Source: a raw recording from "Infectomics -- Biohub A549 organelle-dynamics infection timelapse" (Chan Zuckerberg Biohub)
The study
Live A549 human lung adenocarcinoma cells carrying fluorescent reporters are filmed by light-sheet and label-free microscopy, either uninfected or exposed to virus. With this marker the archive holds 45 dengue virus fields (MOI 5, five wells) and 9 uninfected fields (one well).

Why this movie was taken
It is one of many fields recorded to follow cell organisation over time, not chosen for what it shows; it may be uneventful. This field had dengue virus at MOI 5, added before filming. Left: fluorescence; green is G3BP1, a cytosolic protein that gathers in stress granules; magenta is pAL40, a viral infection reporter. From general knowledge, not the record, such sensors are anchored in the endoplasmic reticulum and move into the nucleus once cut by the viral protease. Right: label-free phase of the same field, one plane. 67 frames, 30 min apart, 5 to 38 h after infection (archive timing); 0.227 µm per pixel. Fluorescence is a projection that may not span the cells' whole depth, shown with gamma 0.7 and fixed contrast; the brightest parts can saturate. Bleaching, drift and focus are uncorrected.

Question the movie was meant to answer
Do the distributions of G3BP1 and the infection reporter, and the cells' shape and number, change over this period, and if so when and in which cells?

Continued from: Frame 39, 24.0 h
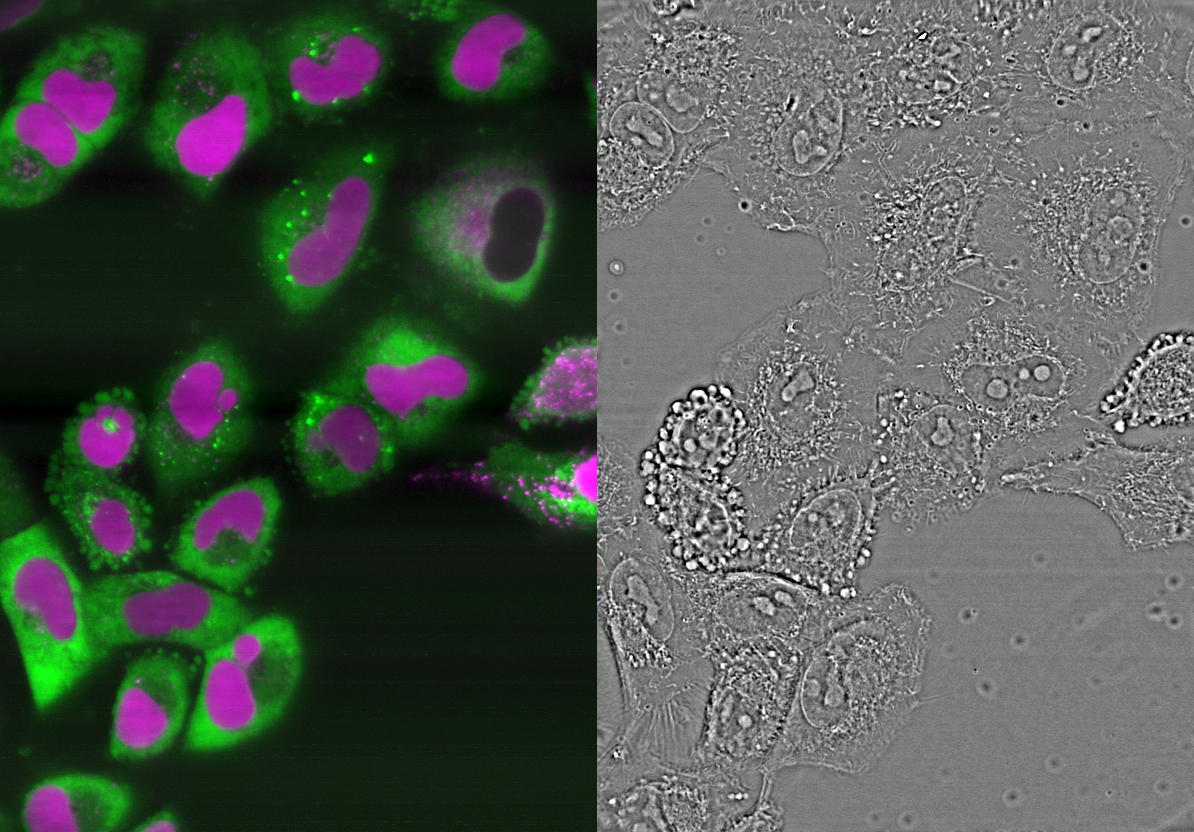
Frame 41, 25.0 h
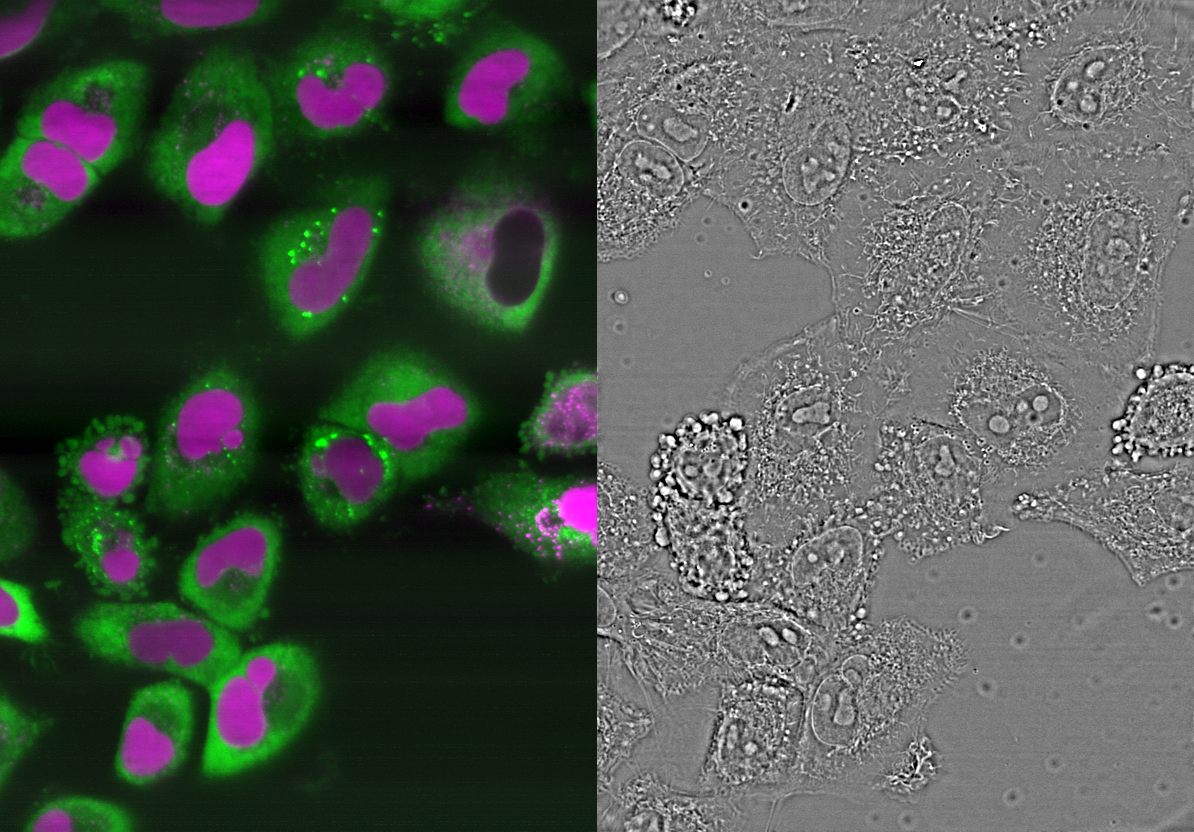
G3BP1 granules now form in one of the two blebbing cells, so contraction and granule assembly can coincide. The lower blebbing daughter beside the elongated cell develops clear granules by 24.5 h and keeps them at 25.0 h. Its nucleus has been lobed since it was born, and by 25.0 h one lobe shows as a small, round, pAL40-filled body with a fainter second lobe beside it, so this is a change of shape or depth rather than condensation. The upper daughter's nucleus is indented around a pocket of G3BP1-containing cytoplasm. Contraction may be squeezing both nuclei, but each still holds pAL40, so neither has visibly ruptured.

The smaller cell of the touching pair gathers larger, brighter granules around its nucleus without clearly having fewer of them, as if condensates grow during a sustained arrest, perhaps partly by fusing. The cell beside the pAL40-dark one keeps its granules, whereas the cell next to the upper daughter loses much of its fine granulation by 25.0 h. The pAL40-dark cell remains granule-free.

Other infected-looking cells stay motile: the bright triangular cell withdraws its broad tail and moves largely out of view, and a lower-cluster neighbour ruffles its free edge.

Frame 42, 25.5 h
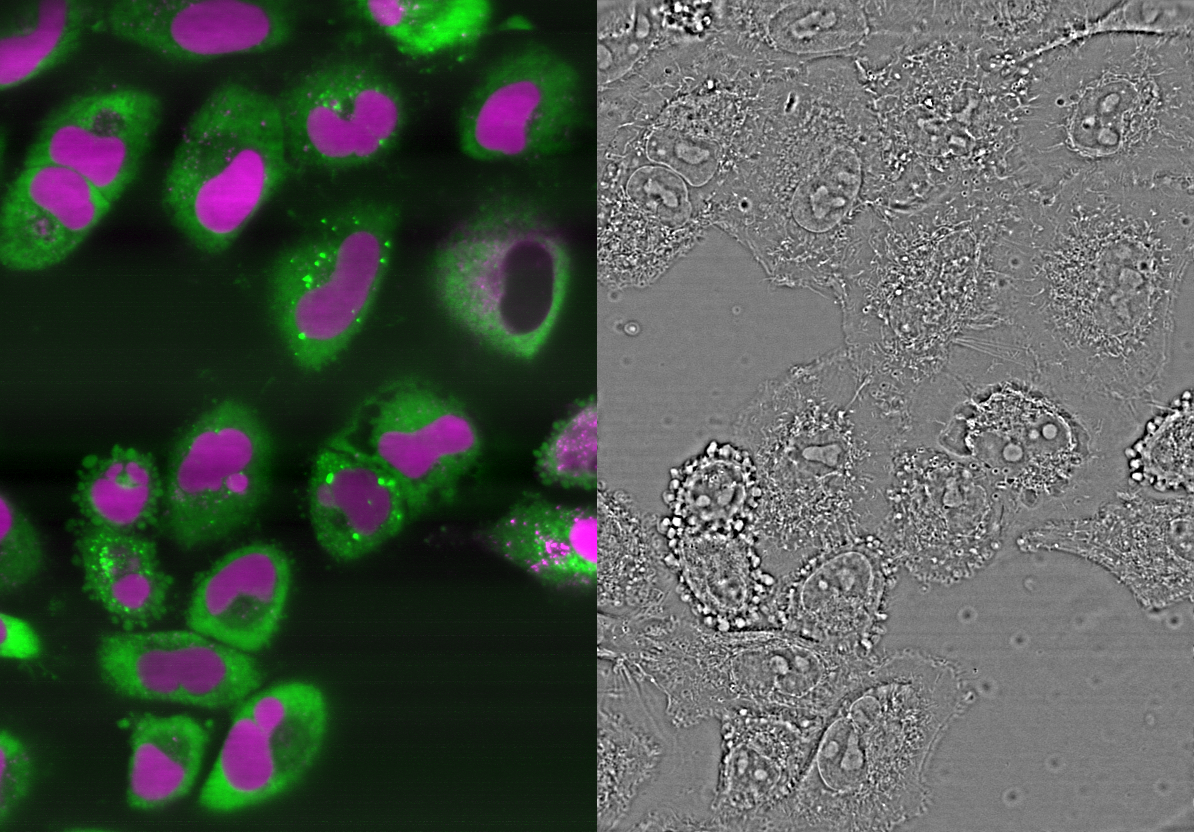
Strong contraction now appears in a pAL40-positive cell with no clear stress granules. Within one frame the larger cell of the touching pair pulls in its spread margin. Its phase outline becomes sharp and scalloped, while G3BP1-poor gaps open between the cell body and the thin rim facing its neighbour. Rapid actomyosin contraction with loss of adhesion probably explains this, the gaps being folds or spaces left by retraction, although vacuoles are possible. Its pAL40-filled, dumbbell-shaped nucleus persists, arguing against mitosis or rupture; recovery is possible, as the blebbing daughters re-spread once.

The lower-cluster cell beside the lower daughter also narrows and blebs at its edge, with G3BP1 still smooth. Contraction therefore does not seem to require visible granules.

The lower daughter keeps its granules, and the smaller cell of the pair retains its largest condensates while some finer ones fade, consistent with coarsening. The pAL40-dark cell remains spread and granule-free.

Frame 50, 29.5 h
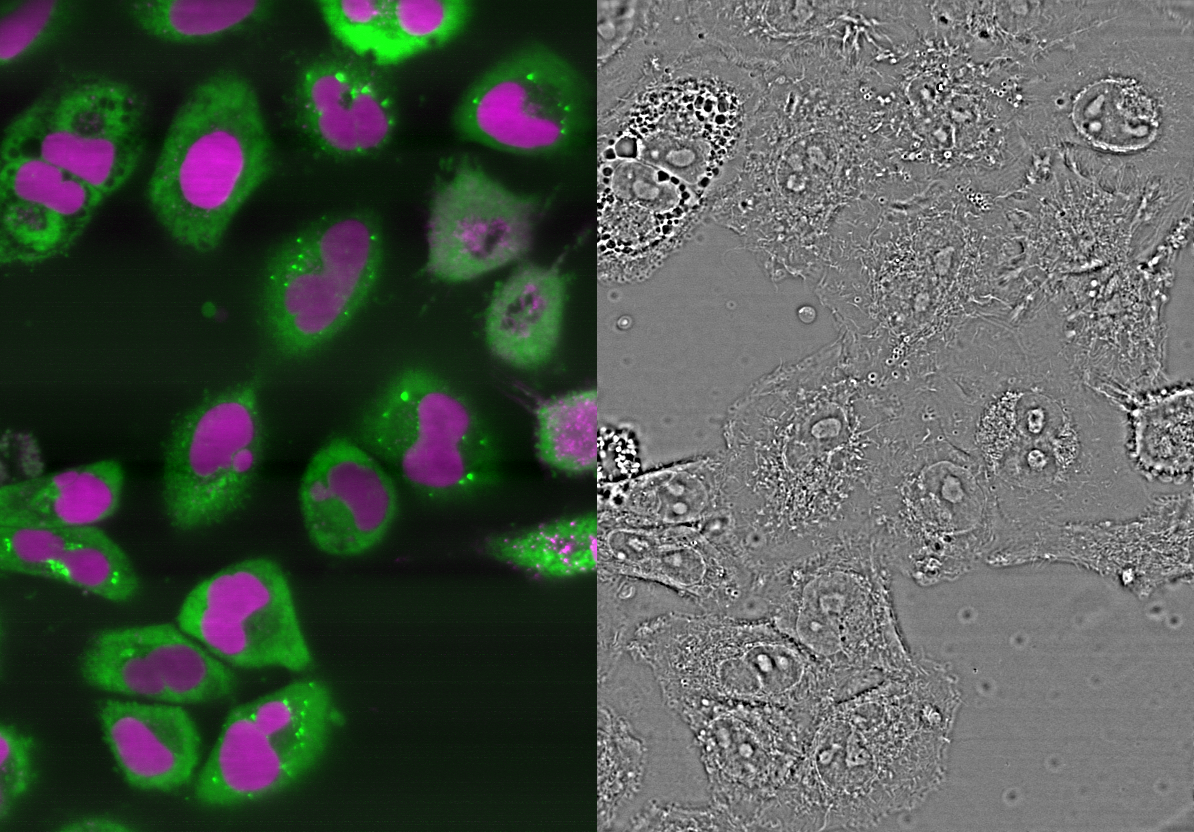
The pAL40-dark cell has divided, still without visible protease activity. It rounds up by 29.0 h on retraction fibres, and by 29.5 h two daughters carry pAL40 puncta around their centres; their nuclei must re-form before nuclear pAL40 can be judged.

Contraction proves reversible. The larger cell of the touching pair closes its G3BP1-poor gaps by 27.0 h and forms granules, its second episode. The upper-right cell opens similar gaps at 26.0 h, closes them by 28.0 h and shows granules by 28.5 h. A shared stress may drive both, with contraction or peripheral swelling first. The smaller cell of the pair dissolves even its large condensates by 27.0 h, so coarsening did not make them permanent. The blebbing daughters smooth, stretch and shift toward the edge by 28.5 h after some seven hours of blebbing, so that was not a dying state; the lower keeps granules. The blebbed cell at the opposite edge also stops blebbing and puts out a process by 29.0 h.

The touching sister cells at the upper left, born at 12.5 h, both fill with round, G3BP1-free spaces by 29.5 h. These are probably fluid-filled vacuoles from swollen endosomes or ER, though lipid droplets remain possible. Their nuclei retain pAL40.

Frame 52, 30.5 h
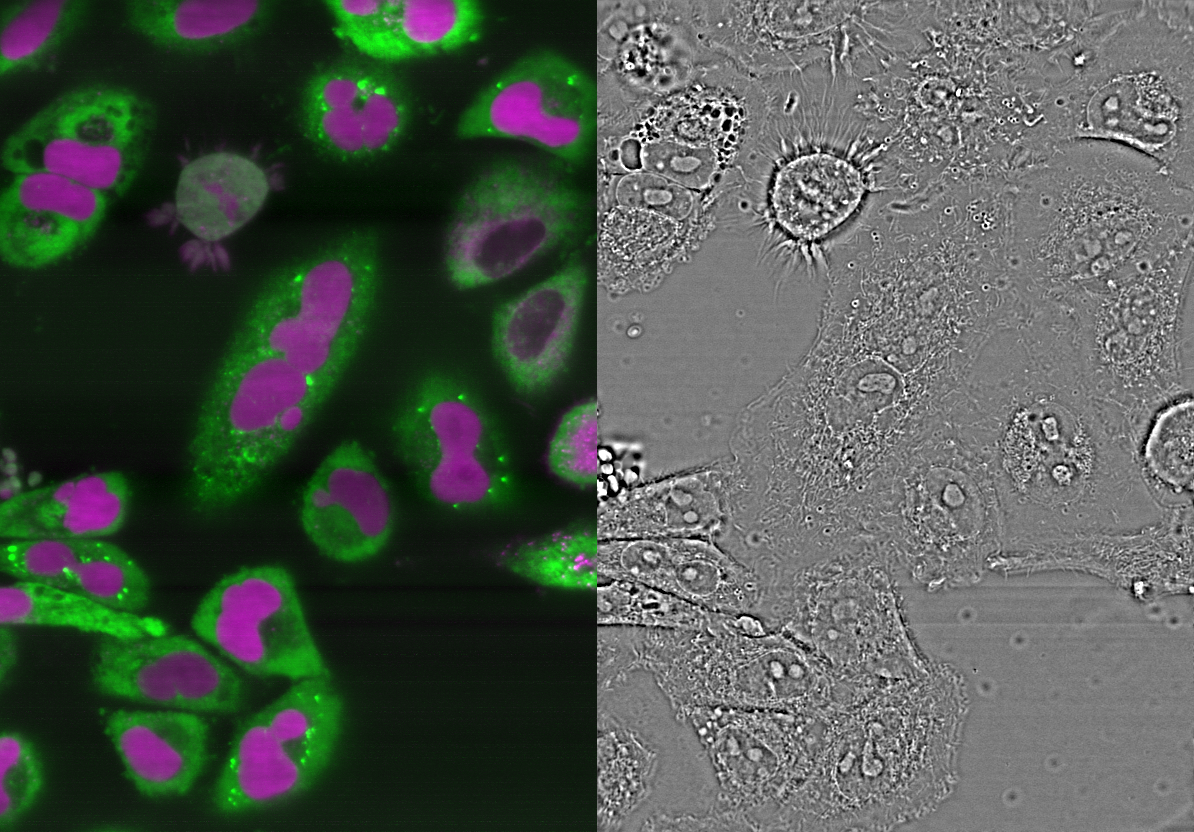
Two pAL40-positive cells in the centre appear to be fusing. At 29.5 h the granule-bearing cell beside the formerly pAL40-dark one was separate from its lower neighbour apart from a faint bridge; by 30.0 h G3BP1 is continuous between them, and by 30.5 h their nuclei lie side by side in one cell body. The brighter lower nucleus dims while the upper one brightens, by about half as the cytoplasms join, and they match by 30.5 h. Opposite changes are what sharing pAL40 through common cytoplasm predicts, and overlap alone would not produce them. Virus-driven fusion or reopening of an old cytokinetic bridge are both possible, although the two have been separate since 5 h. Granules flare at the lower end at 30.0 h, then become smaller and more spread out.

Another pAL40-bright cell enters mitosis: it rounds on retraction fibres, and pAL40 forms a central band by 30.5 h, probably on a metaphase plate. The newly divided daughters of the pAL40-dark cell have re-formed nuclei with only weak pAL40, slightly above their mother's and far below other cells', so high protease activity remains unseen there.

The lower of the vacuolated sisters loses most small spaces, suggesting that swelling is partly reversible.

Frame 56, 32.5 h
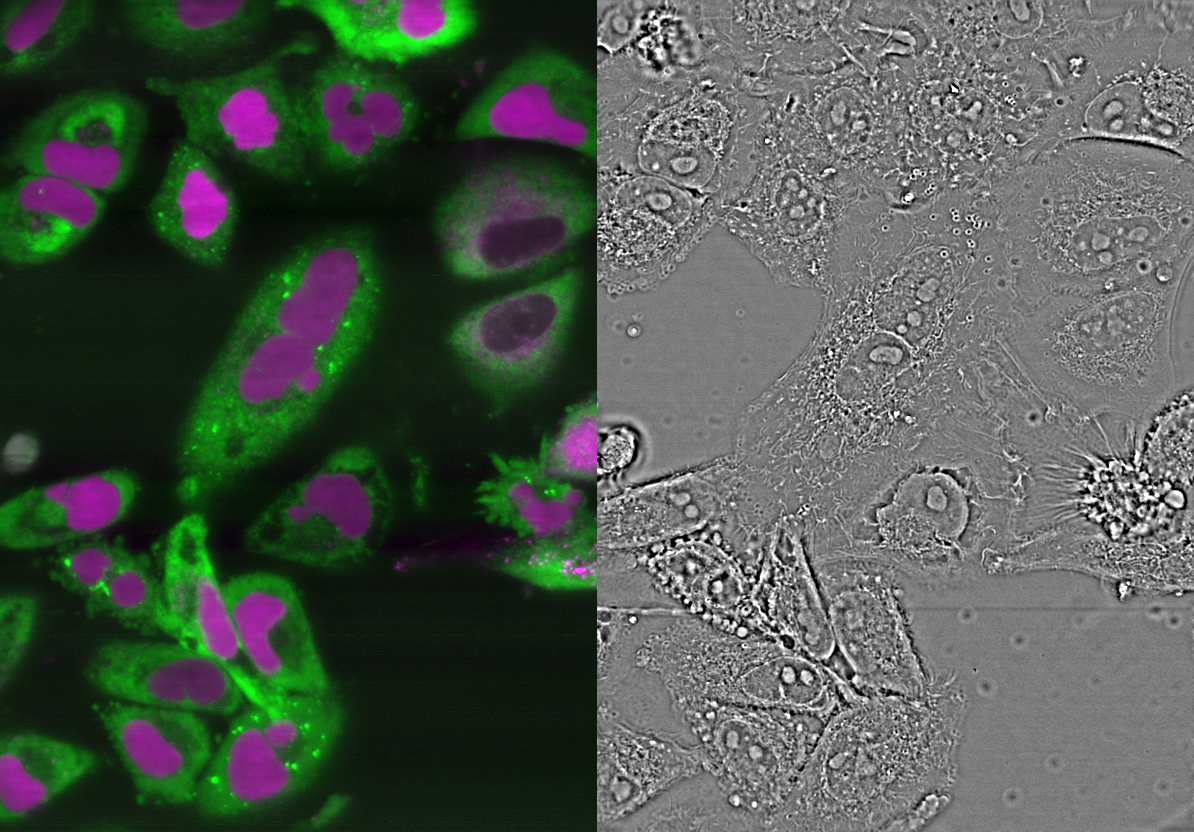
Contraction now hits several pAL40-positive cells. The cell with the dumbbell nucleus, which carried G3BP1 granules, suddenly collapses toward its right-hand neighbour between 32.0 and 32.5 h, leaving retraction fibres and a G3BP1-containing remnant. The lower of the earlier blebbing daughters, with its two nuclear lobes and lasting granules, shrinks and blebs again from 32.0 h after 3.5 h of smooth spreading. The smaller cell of the touching pair, below the fused one, opens G3BP1-poor gaps from 31.5 h, long after its large granules dissolved. Cortical tension is probably outpacing adhesion; all keep pAL40-filled nuclei, so recovery remains possible.

The metaphase cell divides by 31.5 h, and both daughters promptly regain bright nuclear pAL40; small G3BP1 granules appear in the lower one by 32.5 h. In contrast, the daughters of the pAL40-dark cell stay dim-nucleated and granule-free. The lobed-nucleus cell above, granular for some 15 h, turns nearly smooth by 32.5 h.

The formerly blebbed edge cell becomes a smooth sphere at 31.0 h, perhaps in mitosis, and re-attaches by 32.5 h. A bright spindle-shaped cell crawls into the lower cluster, its nucleus elongating as it squeezes between neighbours. The vacuolated sisters clear most spaces by 31.5 h, confirming reversibility. The merged cell's nuclei remain together, supporting fusion.

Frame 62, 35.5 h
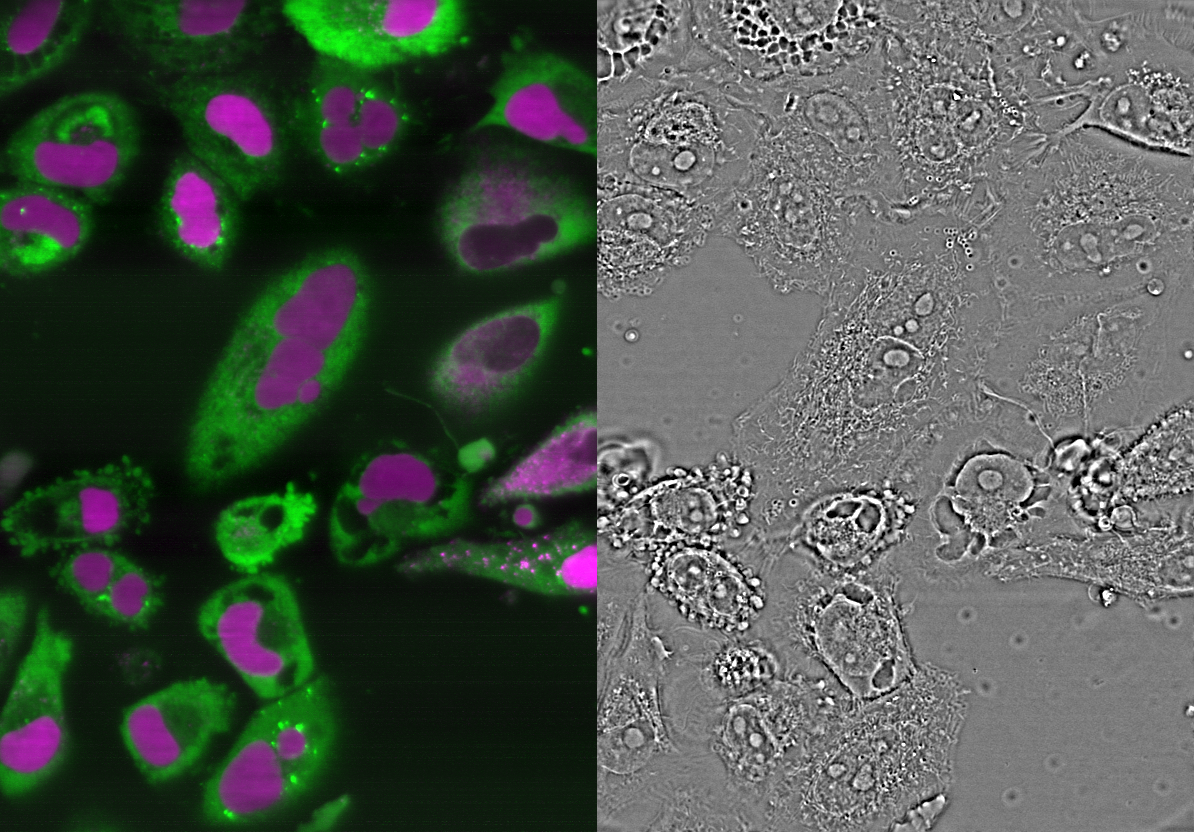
Infected-looking cells are now being lost. The flat, dim-nucleus cell at the left of the lower cluster rounds up at 34.0 h, then loses G3BP1 and nuclear pAL40 by 35.0 h, leaving a shrunken granular remnant. No daughters replace it, so its membrane has probably ruptured. It was among the first cells to show nuclear pAL40, and the first to form granules, and its nuclear signal had been falling since about 14 h. The collapsed dumbbell-nucleus cell breaks into small G3BP1- and pAL40-containing bodies, suggesting apoptotic fragmentation; the recovery I left open now looks unlikely.

The bright spindle cell opens large G3BP1-free spaces and leaves the cluster by 33.5 h. Its small, lobed nucleus still holds pAL40 at 35.0 h; at 35.5 h the cell has rounded around a large space and the nucleus is hard to see, probably covered or out of depth. Similar spaces enlarge in the cell below the fused one and open at the kidney-nucleus cell's edge, while the upper daughter of the blebbing pair blebs again beside its sister.

Granules are not a shared prelude: the fused cell clears them by 34.0 h, while the lobed-nucleus cell above re-forms them at 34.0 h and keeps them. The pAL40-dark daughters remain spread and granule-free.

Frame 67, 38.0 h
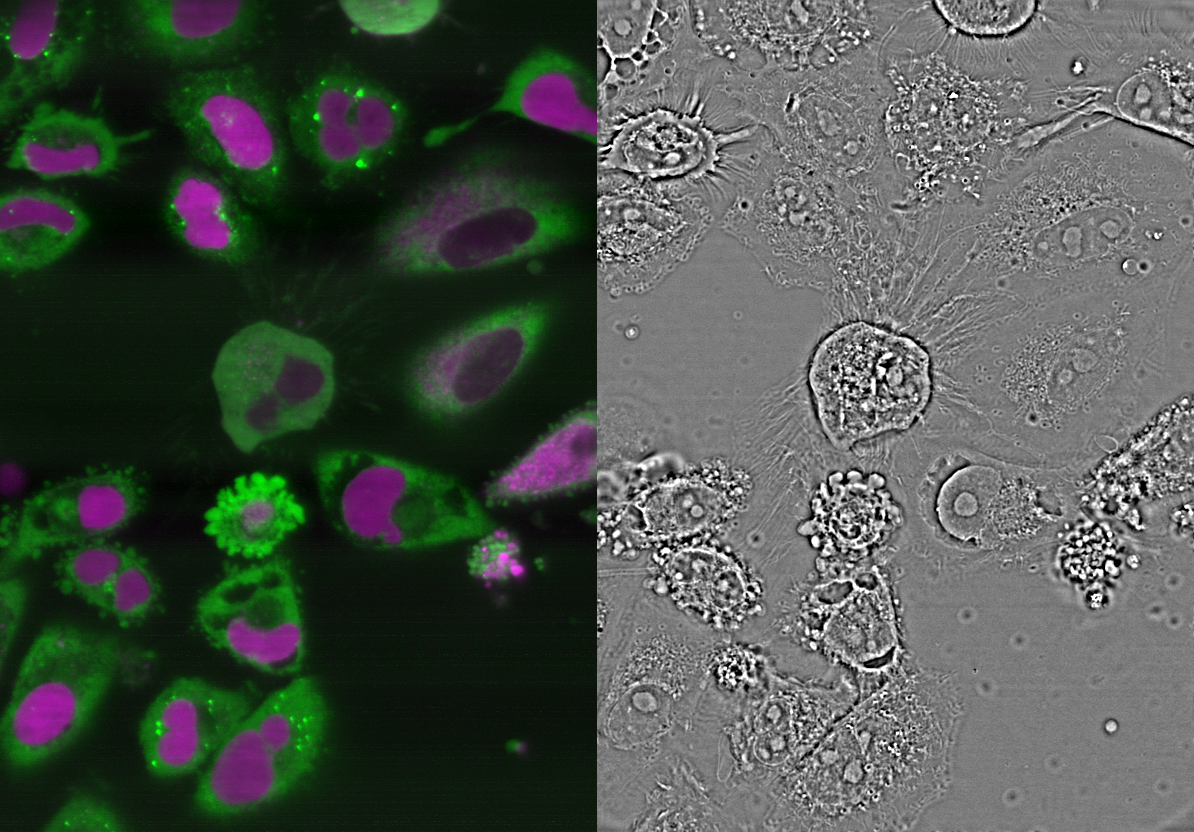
The fused cell loses its hold on the substrate: still spread at 36.5 h, by 37.0 h it has collapsed into a rounded body on long retraction fibres. A few fine G3BP1 granules give way to smooth cytoplasm, and its nuclei shrink and lose pAL40 while still excluding G3BP1. Leakage of pAL40 into the cytoplasm is possible, so this may be early death, but contraction has reversed before. The upper of the vacuolated sisters also pulls in abruptly at 38.0 h, leaving retraction fibres, with its nucleus still pAL40-filled.

The bright cell that left the cluster shows its small pAL40-containing nucleus again from 36.5 h, arguing against mitosis and a leaking envelope. It is blebbed at 37.0 h, smooth at 37.5 h and ringed with blebs at 38.0 h, so its cortex is contracting in bouts. The puncta-rich spindle cell at the edge disappears by 37.5 h, leaving a granular G3BP1- and pAL40-containing body, probably apoptotic fragmentation. An upper-edge cell rounds at 38.0 h with evenly mixed signals; mitosis or rupture cannot be separated.

Swelling stays reversible below the fused cell but grows in the kidney-nucleus cell, while a lower-cluster cell gains granules. The pAL40-dark daughters remain spread and granule-free, strengthening the link between late injury and infection.

